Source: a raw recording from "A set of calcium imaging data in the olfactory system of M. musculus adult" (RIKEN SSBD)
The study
In vivo two-photon calcium imaging of the adult mouse olfactory system, from sensory neurons to mitral/tufted cells, comparing activity during nasal airflow and during odors at several dilutions.

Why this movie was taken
It is one trial of a concentration series that also includes blank trials, other butyric acid dilutions and 'Hex'. The mouse is living and tracheotomized, with artificial sniffing, one cycle per 0.6 s (inferred). GCaMP3 (brighter when calcium rises) reports mitral/tufted cells of the olfactory bulb, inferred to be their dendrites in glomeruli; no label marks individual structures. Odor: butyric acid 1:900 (inferred from the file label). Stimulus and sniff times are not recorded; odor onset is inferred at about 55 s, and its end is unknown. Both panels show the same 509 x 24 µm strip. Top: fluorescence, lightly smoothed. Bottom: dF/F against the mean of 48-53 s, 4 µm blur: black no change, red +30%, yellow +80%, white +150% or more, blue -25%, cyan -50%. 207 frames, 0.106 s apart, each the mean of 3 scans, cover 48.0-69.8 s of a 73 s recording. No motion or bleaching correction; the detector offset is not subtracted.

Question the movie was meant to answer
Does fluorescence along the strip change around the inferred odor time and, if so, where, when and in which direction?

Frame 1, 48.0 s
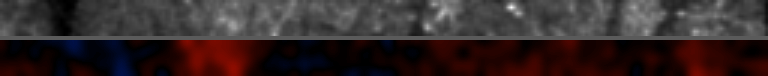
The mitral and tufted cells filmed here are the output neurons of the mouse olfactory bulb. Each normally sends one apical dendrite into a single glomerulus, where axons from sensory neurons sharing one odorant receptor release glutamate onto its tuft, while periglomerular and granule cells inhibit it. GCaMP3 brightens as calcium enters these dendrites during spiking and synaptic input, so a glomerulus should report the pooled activity of its sister cells. In other work, sensory neurons also respond to the pressure of nasal airflow, so artificial sniffing alone can drive these cells rhythmically. The trial asks how butyric acid adds to, or suppresses, that drive.

The bulb is now in its pre-odor state, about 7 s before the inferred onset, but it is not silent. Fine, mottled neuropil, probably dendritic tufts, fills the strip, broken by dark gaps that may be vessels or glomerular borders. One patch about 50 µm wide, roughly a quarter to a third of the way along, sits about 15% above its own baseline mean, with weaker elevation toward the opposite end. This patch probably reflects sniff-driven or spontaneous calcium in one glomerulus's tufts; a single frame cannot separate these from tissue movement.

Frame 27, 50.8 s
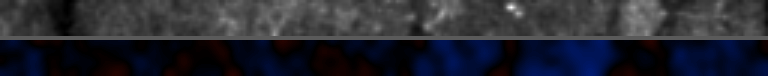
Still before the inferred odor, many mitral and tufted dendrites already pulse at the pace of the artificial sniff, so airflow is probably driving them. A stretch about 130 µm long, bounded by two dark gaps, peaks 7-10% above its mean near 49.3, 49.8 and 50.4 s, dips below it between pulses and is in a trough now. The narrow bright patch beyond it, the last stretch and the near end keep the same rhythm of about 0.6 s, with the patch slightly ahead of the long stretch. In other work, airflow alone excites sensory axons in about half of glomeruli, to differing degrees (PMC13116878).

The patch raised by about 15% at the start fell close to baseline within 0.4 s and has not returned as strongly. That makes it a brief event, and the speed fits calcium clearance plus GCaMP3's decay of a few hundred milliseconds. The neuropil just before the first of the two gaps hardly pulses although it is about as bright, and fine landmarks hold their place, so tissue movement or a common focus shift cannot explain the rhythm. Each compartment may be one glomerulus with its own strength of airflow drive.

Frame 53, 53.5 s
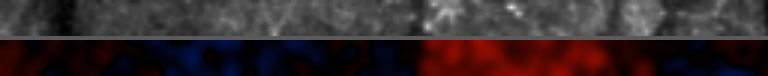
The long compartment between the two dark gaps gives its strongest sniff-paced pulse so far, about 1.5 s before the inferred odor. Its mitral and tufted dendrites go from about 7% below baseline at 53.1 s to 12-13% above it at 53.5 s, higher in places, with the rise stopping sharply at one gap and tapering near the other. The neuropil on the far side of the sharp border stays near baseline, which supports one glomerulus's sister dendrites acting together. Fine landmarks stay in place, so tissue movement is an unlikely cause.

The same dendrites pulsed at about 51.1, 51.6, 52.2 and 52.9 s, reaching 7-9% and then only 3%, with a return below baseline each time. The rise now is the next beat of the same rhythm of about 0.6 s, so airflow is its likeliest drive, with strength varying from sniff to sniff. The near end, the patch and the last stretch also pass through troughs near 52.5 and 53.1 s, as expected from shared airflow. Odor arriving earlier than inferred cannot be excluded, but the pulse keeps the usual timing.

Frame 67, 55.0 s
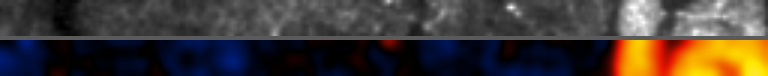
The mitral and tufted dendrites at the far end of the strip now respond abruptly. The narrow bright patch and the last stretch beyond its dark gap begin to rise at 54.9 s and reach roughly 60% above baseline on average at 55.0 s, 75-80% in places, several times any earlier burst. This matches the inferred odor onset, so butyric acid probably reached sensory neurons whose receptors bind it, and their glutamate release drove synchronized spiking and calcium entry in the tufts. Fine structures stay in place and the activity stops sharply at the gap bordering the long compartment, so tissue movement cannot explain it. The two regions may be two tuned glomeruli or one crossed by a vessel.

The long compartment does not join in yet. It pulsed to about 13% at 54.0 s and again at 54.7 s and is now slightly below baseline, in the trough that its sniff rhythm predicts. Its pulses are somewhat stronger than before 53 s but keep their pace, which fits airflow drive of varying strength. Lateral inhibition is possible, but this dip is no larger than earlier sniff troughs.

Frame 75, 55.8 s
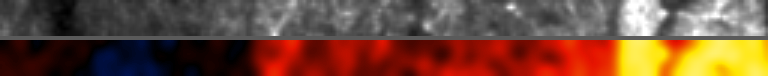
The odor response in the far-end tufts stays strong for longer than one sniff, while much of the strip joins in weakly and in pulses. The narrow patch and last stretch climb past 100% by 55.2 s and average 110-120% at 55.4 s, nearing 150% in places of the last stretch, then ease to about 90% by 55.8 s. The patch dips at 55.6 s and turns up slightly at 55.8 s, so sniff-paced input still shows through. Continued sensory input, blurred by GCaMP3's slow decay, probably keeps calcium high between sniffs.

By 55.3-55.4 s the long compartment and the near end rise 20-25%, and the neuropil beyond the gap about 15%. These dendrites partly fade by 55.5 s, but the long compartment and adjoining neuropil rise again to about 20% at 55.8 s, one sniff cycle later; the near end and a stretch about 120-165 µm along do not. Their fading while the far end stays high argues against scattered light. The drive may be weak odor binding or airflow itself; small focus shifts remain possible.

The long compartment is thus keeping its usual sniff timing, with larger pulses, and activity on both sides of its gap can come from shared airflow. The tufts beside the near-end gap stay slightly below baseline, possibly inhibited.

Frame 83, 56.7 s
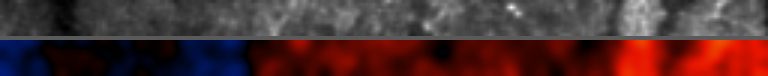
The strong odor response is collapsing about a second after it began, so its drive has probably dropped sharply. Calcium in the far-end tufts falls from 80-90% above baseline at 55.9 s to 25-30% now; the narrow patch drops first and the last stretch follows about 0.1-0.2 s later. This speed fits calcium clearance plus GCaMP3 decay after most spiking stops. Feedback inhibition, receptor adaptation or odor ending are all possible.

The long compartment and adjoining neuropil keep pulsing: they fade by 56.1-56.3 s, then rise to about 20% at 56.5 s. The spacing from the last pulse, about 0.6 s, supports sniff-locked input. The far end keeps falling through this pulse, so a common focus shift cannot explain both.

The near end sinks 5-10% below baseline at 56.3-56.4 s, then briefly recovers. The stretch about 120-165 µm along stays about 5% low and ends sharply against the active neuropil, suggesting inhibition or lost airflow drive specific to certain glomeruli.

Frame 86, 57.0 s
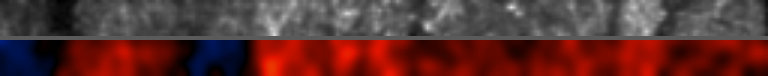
The odor-driven calcium at the far end is nearly spent, while a new, probably sniff-driven pulse recruits mitral and tufted dendrites elsewhere. The last stretch declines steadily from about 25% above baseline to 12%; the narrow patch eases to about 20% and stops falling. Their input probably remains weak, leaving calcium clearance and GCaMP3 decay to dominate.

The tufts about 50-125 µm along, beside the near-end gap, rise first, to nearly 10% at 56.9 s and 15% at 57.0 s. The neuropil at 165-265 µm follows at 57.0 s, jumping from about 7% to 22%, with a weaker rise in the long compartment. This order suggests glomeruli with different sniff latencies, though one cycle cannot establish it. Opposite changes at the far end argue against a common focus shift.

Dendrites at 125-165 µm stay slightly below baseline between two active regions, consistent with local inhibition or missing drive. The tufts beside the near-end gap are not steadily suppressed, as I suggested at 55.8 s.

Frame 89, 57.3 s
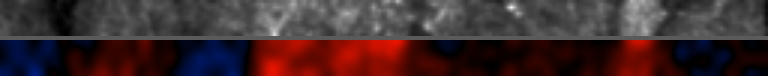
The sniff-driven pulse peaks and then ends at different times in neighbouring dendrites, so their inputs or clearance must differ. The neuropil at 165-265 µm averages about 30% at 57.1 s, 45-50% in its brightest parts, and is still near 20% now. The long compartment peaks with it at about 18% but is almost back to baseline, and the tufts beside the near-end gap fade too. Decay of GCaMP3 alone should shrink them all by similar fractions, so the persistent neuropil probably still receives sensory input or keeps spiking. Its signal stops sharply at the long compartment's gap, which again favours separate glomeruli there.

The narrow patch holds near 20% until 57.2 s, then slips to about 15%, while the last stretch drops to about baseline. Their separate time courses favour two glomeruli over one crossed by a vessel. The patch was probably re-excited by this pulse, so its odor drive was not simply running down. Dendrites at 125-165 µm remain slightly suppressed throughout, consistent with local inhibition or missing drive.

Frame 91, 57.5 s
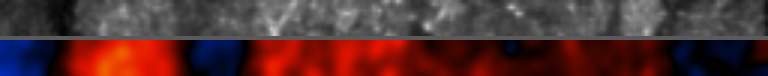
The tufts beside the near-end gap lead a new, probably sniff-driven pulse, much stronger than their last. Mitral and tufted dendrites across about 45-120 µm climb from about 6% above baseline at 57.3 s to 15% at 57.4 s and 31% at 57.5 s, with a peak near 45% inside the compartment. They previously rose first at 56.9 s, about one sniff cycle earlier, so a second cycle supports a short-latency glomerulus. The stronger rise may reflect late odor drive, spike-dependent amplification or waning inhibition.

The neuropil at 165-265 µm eases to about 13% at 57.4 s, then turns up to 22% at 57.5 s along with weak activity in the long compartment. These are probably the later followers. The near end stays 5-10% and the 125-165 µm dendrites about 5% below baseline, flanking the active tufts; such sharp contrast fits lateral inhibition or absent drive, and argues against a common focus shift. The narrow patch levels off near 8-9%, so it has hardly joined this pulse.

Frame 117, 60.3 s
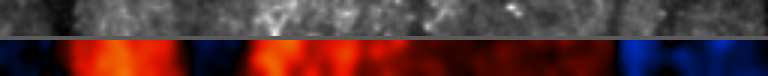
The tufts beside the near-end gap now carry the strongest activity, about 5 s after the inferred odor onset, while the first responders are suppressed. They fire on every sniff, about 0.6 s apart, and the bursts grow from about 35% above baseline at 57.6 s to 45, 58, 61 and 64% by 60.0 s. The level between bursts climbs too, from 18% to about 33%, and 60.3 s falls in such a trough. A slow component therefore underlies the sniff pulses; late odor drive, calcium carried over between sniffs or released inhibition could cause it.

The neuropil at 165-265 µm pulses at the same pace but about 0.1 s later, to 31-48%, and is strongest at 60.1 s; the long compartment repeats pulses of 20-25% without growing. Their different delays and build-up separate their inputs and argue against a shared focus shift.

The narrow patch drops below baseline by 57.9 s and deepens to about -10%, with its sniff pulses much reduced, outlasting simple GCaMP3 decay. Its dendrites have probably lost airflow drive through inhibition or adaptation, though bleaching may contribute. The last stretch also dips but still pulses with nearly its pre-odor strength, to about 7% at 59.8 s, again favouring two glomeruli.

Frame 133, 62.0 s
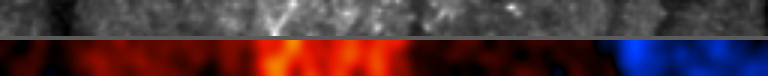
The late response in the tufts beside the near-end gap ends, leaving the neuropil at 165-265 µm most active. The tufts surge to about 67% above baseline at 60.6 s and 57% at 61.1 s, dip to 34% between, manage only about 25% on the next sniff at 61.7 s and are at 13% by 62.0 s. The spacing fits sniff-locked bursts on a slower component that now collapses.

The neuropil keeps pulsing, to 38% at 61.2 s and 43% at 61.9 s, so it probably has separate, prolonged drive. The long compartment's pulse shrinks from about 24% at 61.2 s to 10%, and it returns to near baseline.

As the tufts decline, the near end recovers to about 7% and the 125-165 µm dendrites reach nearly 20% at 61.8 s. This timing fits release from lateral inhibition, though independent input is possible. The narrow patch deepens to about -18%, -25% in places. The last stretch pulses to 8-10% at 60.5 and 61.1 s, then drops to -12% and stops pulsing, while other dendrites still follow the sniff; airflow evidently still reaches the nose, so local suppression is likelier than lost airflow overall. Because several regions change together at 61.3-61.8 s, odor delivery may be ending here.

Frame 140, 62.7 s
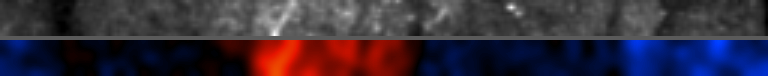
The neuropil at 165-265 µm still receives pulsed drive as most other mitral and tufted dendrites quieten. Its calcium eases to about 23% above baseline at 62.2 s, climbs to 45% within two frames at 62.4 s, then declines to about 20% by 62.7 s. The fast rise and slower fall fit a synchronized, probably sniff-driven burst followed by clearance and GCaMP3 decay. The strongest rise, near 75%, follows a bright oblique process, probably a dendrite of one of these cells.

The long compartment shares the pulse weakly, going from slightly below baseline to about 10% and back. The narrow patch stays near -15% and the last stretch near -13% throughout, and neither clearly joins, consistent with continued suppression; bleaching may add to it.

The tufts beside the near-end gap manage only about 6% before returning to baseline, so their late response has ended. The near end swings from about baseline to -7%, no deeper than its pre-odor sniff troughs, so this dip is ordinary and says nothing new about release from lateral inhibition.

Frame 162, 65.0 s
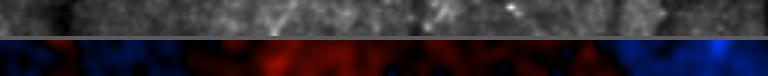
The mitral and tufted cells are returning from a prolonged odor-period response to pulsed activity, probably paced by airflow. The neuropil at 165-265 µm peaks on every sniff, about 0.6 s apart: 35% above baseline at 63.0 s, 24% at 63.7 s, 32% at 64.2 s and 18% at 64.8 s, up to about 70% along its oblique process. It settles to about 8% by 65.0 s, so its slow component is probably waning. The long compartment pulses with it, strongest at about 20% at 64.2 s, and returns near baseline each time.

The narrow patch climbs out of suppression step by step: its pulses reach about 4% at 63.4 s, 7% at 64.1 s and 9% at 64.6 s, and its troughs rise from -14% to about -7%. It keeps the same 0.6 s pace but peaks roughly 0.15 s before the neuropil, so earlier sensory input is a simple explanation for the offset. This recovery corrects my reading of continued suppression and makes bleaching an unlikely main cause. The last stretch stays near -13% and almost without rhythm, apart from a small upturn near 64.8 s, supporting separate glomeruli.

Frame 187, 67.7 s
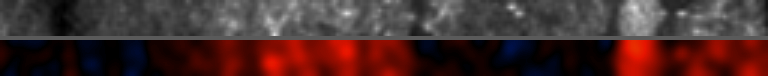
The two far-end regions that first responded to the odor come out of suppression, each on its own schedule. Tufts in the narrow patch burst on every sniff, to about 9% above baseline at 65.2 s, 16% at 65.9 s and 25-27% at 66.4, 67.0 and 67.7 s, falling to about baseline between. The last stretch starts about a second behind: its pulses reach -5% at 65.9 s, 6% at 66.5 s and 15% at 67.1 s, and it is rising again now. Returning airflow drive, waning inhibition or rebound could explain this; when the odor ends is unknown. Recovery of the last stretch makes bleaching an unlikely main cause of its long dip.

The neuropil at 165-265 µm pulses at the same pace with shrinking size, from 17% at 65.5 and 66.0 s to 9% at 67.3 s, then rises more strongly to about 18% now, so its drive persists at a lower level. The patch leads it by about 0.1 s on these beats. The long compartment also follows each sniff, with small peaks of 3-11%. Shared pace with different delays points to one airflow rhythm reaching several glomeruli.

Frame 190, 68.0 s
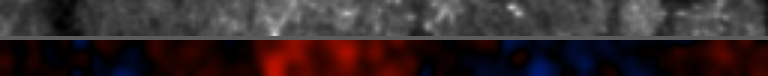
The pulse ends across the strip, and the dendrites clear calcium at different rates. The narrow patch peaks at 67.7 s at about 25% above baseline and falls to 15, 6 and just below zero in successive frames. The neuropil at 165-265 µm and the last stretch peak one frame later, near 25% and 19%, and are still about 12% and 5% up at 68.0 s. The patch therefore probably received earlier or briefer drive. Its fall is fast for GCaMP3 decay to zero, but the baseline averages over earlier sniffs, so decay toward a level below it is expected and does not need inhibition.

The long compartment joins weakly at 67.8 s, at about 7%, then drops just below baseline by 68.0 s, lower in places. Because this drop touches nearly every region together, a common airflow trough is likely, though a small focus shift could add to it.

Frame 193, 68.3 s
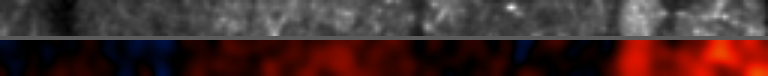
The two far-end regions that first answered the odor fire again, with the narrow patch leading. Its tufts rise from just below baseline at 68.0 s to about 9% at 68.1 s and 25% at 68.2 s, then level off. The last stretch is still at baseline at 68.1 s, reaches 11% at 68.2 s and 25% at 68.3 s, near 40% along fine processes that are probably dendrites. The patch also led in the pulse about 0.6 s earlier, so this is probably the next sniff, with input reaching the patch's glomerulus about 0.1 s sooner. Before the odor the two regions pulsed almost together, so this lag is probably not a fixed property of their sensory inputs. The larger rise in the last stretch suggests returning drive or waning inhibition; late odor is possible.

Elsewhere, the neuropil at 165-265 µm fades to about 9%, and the long compartment stays near -5% until 68.2 s before returning to baseline. These opposite changes argue against a common focus shift.

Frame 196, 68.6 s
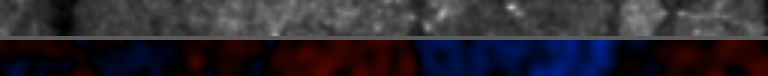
The sniff-paced pulse ends at the far end and passes briefly to other mitral and tufted dendrites, before the long compartment falls into its trough. The narrow patch drops from about 22% above baseline to just below it within 0.3 s, while the last stretch falls from 25% to about 4%, again trailing the patch. Most of their spiking has probably stopped. So fast a return suggests that baseline, an average over pre-odor sniffs, already contains airflow-driven calcium.

The dendrites at 125-165 µm, often suppressed earlier, rise to about 12% at 68.4 s and fade by 68.6 s, so probably some late-phase drive has returned. The neuropil beside them declines from about 9% to 5%.

The long compartment sinks from near baseline at 68.4 s to about -7%, slightly sooner in the half nearer the patch. It also dipped near 68.0 s, and its pre-odor troughs were as deep, so this is most simply a sniff trough and needs no lateral inhibition. The sharp contrast with the still-raised neuropil across its gap argues against a common focus shift.

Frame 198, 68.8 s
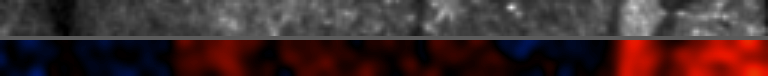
The glomerular tufts at the far end fire on a further, probably sniff-driven pulse, again with the narrow patch first. Its dendrites rise from about baseline to 15% at 68.7 s and 23% at 68.8 s, while the last stretch, still near 4% at 68.7 s, leaps to 23% only at 68.8 s. The previous pulse began about 0.6 s earlier with the same lag of roughly 0.1 s, so input probably now reaches the patch's glomerulus earlier in each sniff. The last stretch nearly matches its previous peak, so its drive has probably returned rather than merely rebounded once.

The long compartment stays near -6% at 68.7 s, then recovers to about 4% near its gap and close to baseline elsewhere. Its troughs, also about 0.6 s apart, fit sniff pacing.

The 125-165 µm dendrites rise again to about 10%, now with the far end, so their late phase was not fixed. The near end and neighbouring tufts slip slightly below baseline, arguing against a common focus shift.

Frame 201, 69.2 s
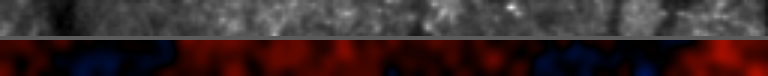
The sniff-paced pulse sweeps through the glomeruli in order, ending first where it began. The narrow patch's tufts fall from about 23% above baseline to 15, 4 and just below zero in successive frames. The last stretch instead climbs to nearly 30% at 68.9 s and is still 12% up at 69.2 s. This third consecutive patch lead shows a consistent difference in timing for now, through earlier sensory input or inhibition that cuts the patch's burst short; before the odor the two regions pulsed almost together.

The 125-265 µm dendrites and the half of the long compartment nearest its gap follow, reaching about 11-15% at 68.9-69.1 s. The compartment's patch-side half rises less and is back at baseline by 69.2 s. Its halves differ in size here but keep the same sniff timing, so one glomerulus with uneven tufts remains possible.

The tufts beside the near-end gap stay at or slightly below baseline as both flanks rise, so they have lost their earlier leading role, probably through weaker drive or inhibition; a common focus shift would not spare them.

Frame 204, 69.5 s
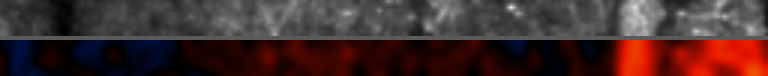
The far-end glomeruli fire together on the next pulse, and the narrow patch leads for a fourth consecutive cycle. Its mitral and tufted dendrites go from about baseline at 69.2-69.3 s to 26% above it at 69.4 s and 31% at 69.5 s, near 40% in places. The last stretch is still clearing its previous calcium, bottoming near 3% at 69.3 s, and jumps to 27% only at 69.5 s. The 0.6 s spacing matches the sniff cycle, so the lag probably reflects input that now arrives earlier in the sniff in the patch's glomerulus. The patch's peak is slightly higher than in recent cycles, so its drive is not running down.

The long compartment sinks to about -4% at 69.3 s, a little lower in its patch-side half, then recovers to baseline or slightly above. Both halves rise and fall together, which weakens their difference as an argument against a single glomerulus. The near end and neighbouring tufts stay a few percent down, so the rise remains selective.

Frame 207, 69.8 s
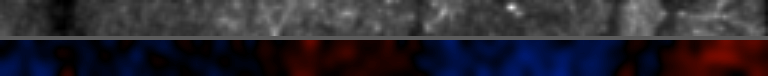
The sniff-paced pulse ends with the far-end glomeruli clearing in the usual order, and the bulb finishes the movie in the rhythm it already showed before the odor. The narrow patch's dendrites fall from about 31% above baseline to 20, 11 and zero in successive frames, while the last stretch peaks at 69.5-69.6 s and is still about 8% up. Their sniff pulses are about twice as large as before the odor, so the far end has not simply returned to its starting state. The 165-265 µm neuropil stays about 3% up as the 125-165 µm dendrites slip to baseline.

The long compartment drops from about 5% above baseline to -6%, its patch-side half slightly deeper. This trough falls about 0.6 s after the last, again supporting sniff pacing.

Overall, glomeruli changed selectively around the inferred odor: early excitation then suppression at the far end, late excitation near the other. A blank trial of this series lacks the large early rise, the far-end suppression and the late burst, but its last stretch still pulses to 20-30% from about 55 to 61 s, so part of the change may come from switching the airflow.

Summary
Sensory axons excite mitral and tufted dendrites in olfactory bulb glomeruli, while local interneurons can inhibit them; GCaMP3 reports the resulting calcium. Before the inferred odor (48-54.8 s), the long compartment, narrow patch, last stretch and near end already pulsed every 0.6 s, matching the sniff cycle, up to about 15%, while the 165-265 µm neuropil barely did. At 54.9-55.0 s the two far-end regions, the narrow patch and last stretch, rose abruptly, averaged 110-120% at 55.4 s, then fell to 25-30% by 56.7 s. Both sank below baseline from about 57.9 s, to -18% and -12% by 62.0 s, and the last stretch lost its rhythm for about 3 s. Meanwhile, tufts beside the near-end gap fired on each sniff, growing to about 65% at 60.0-60.6 s and ending by 62.0 s. Neuropil at 165-265 µm pulsed longer, to 30-50% until about 64.2 s. The patch recovered from about 63.4 s and the last stretch from about 66.5 s, and by the end both pulsed about twice as strongly as before the odor. Airflow therefore probably drives a rhythm throughout that odor reshapes glomerulus by glomerulus.

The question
The movie answers this largely. Fluorescence clearly changes near the inferred onset, differently along the strip. The far end rises first (54.9-55.9 s), is still 25-30% up at 56.7 s and is suppressed at 62.0 s. Tufts beside the near-end gap rise mainly at 57-61.7 s; the 165-265 µm neuropil is raised from 55.3 s, mostly after 57 s, and still strongly at 62.0 s. The long compartment shows sniff pulses of up to about 25%, larger than before. Opposite, sharply bordered changes and stable landmarks argue against movement or a common focus shift. One blank trial of the series lacks the large early rise, the far-end suppression and the late tuft burst, while the 1:2700 trial repeats the first two and the 1:100 trial has a larger, earlier tuft response. Odor is therefore the likely cause of these. The blank is not flat, however: its last stretch pulses to 20-30% from about 55 to 61 s, perhaps from the switch in airflow or traces of odor. Several regions change together near 61.5 s here too, so delivery may end then, but stimulus times are not recorded and each condition was compared in one trial. Without offset subtraction, percentages are approximate, and probably underestimated if the offset is positive.

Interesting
1. The timing of the two far-end regions within the sniff changed. They pulsed almost together before the odor (patch ahead by about 0.03 s), the last stretch led by about 0.15 s at 58-61 s, and the patch led by about 0.1 s at 66-69.8 s. The order is fairly secure and recurs at 1:2700 but not in the blank, so it is not a fixed latency; the lags are only one to two frames. Faster line scans with recorded sniff times, at several airflow rates, could test it.

2. The far-end dendrites went from strong excitation to seconds below baseline, then recovered. Inhibition or receptor adaptation may have removed tonic airflow drive. The dip is clear, repeats at 1:2700 and is absent in the blank, and its recovery makes bleaching an unlikely main cause; the mechanism is uncertain. Imaging sensory axon terminals alongside these dendrites, or blocking GABA receptors locally, would separate the two.

3. Tufts beside the near-end gap responded seconds late, while the near end averaged a few percent below baseline. Slow odor recruitment is likely, since the response is stronger and earlier at 1:100. Lateral inhibition from these tufts is doubtful, because at 1:2700 the near end dipped more although the tufts hardly responded. Repeated odor and blank trials, then silencing of periglomerular or granule cells, could test it.

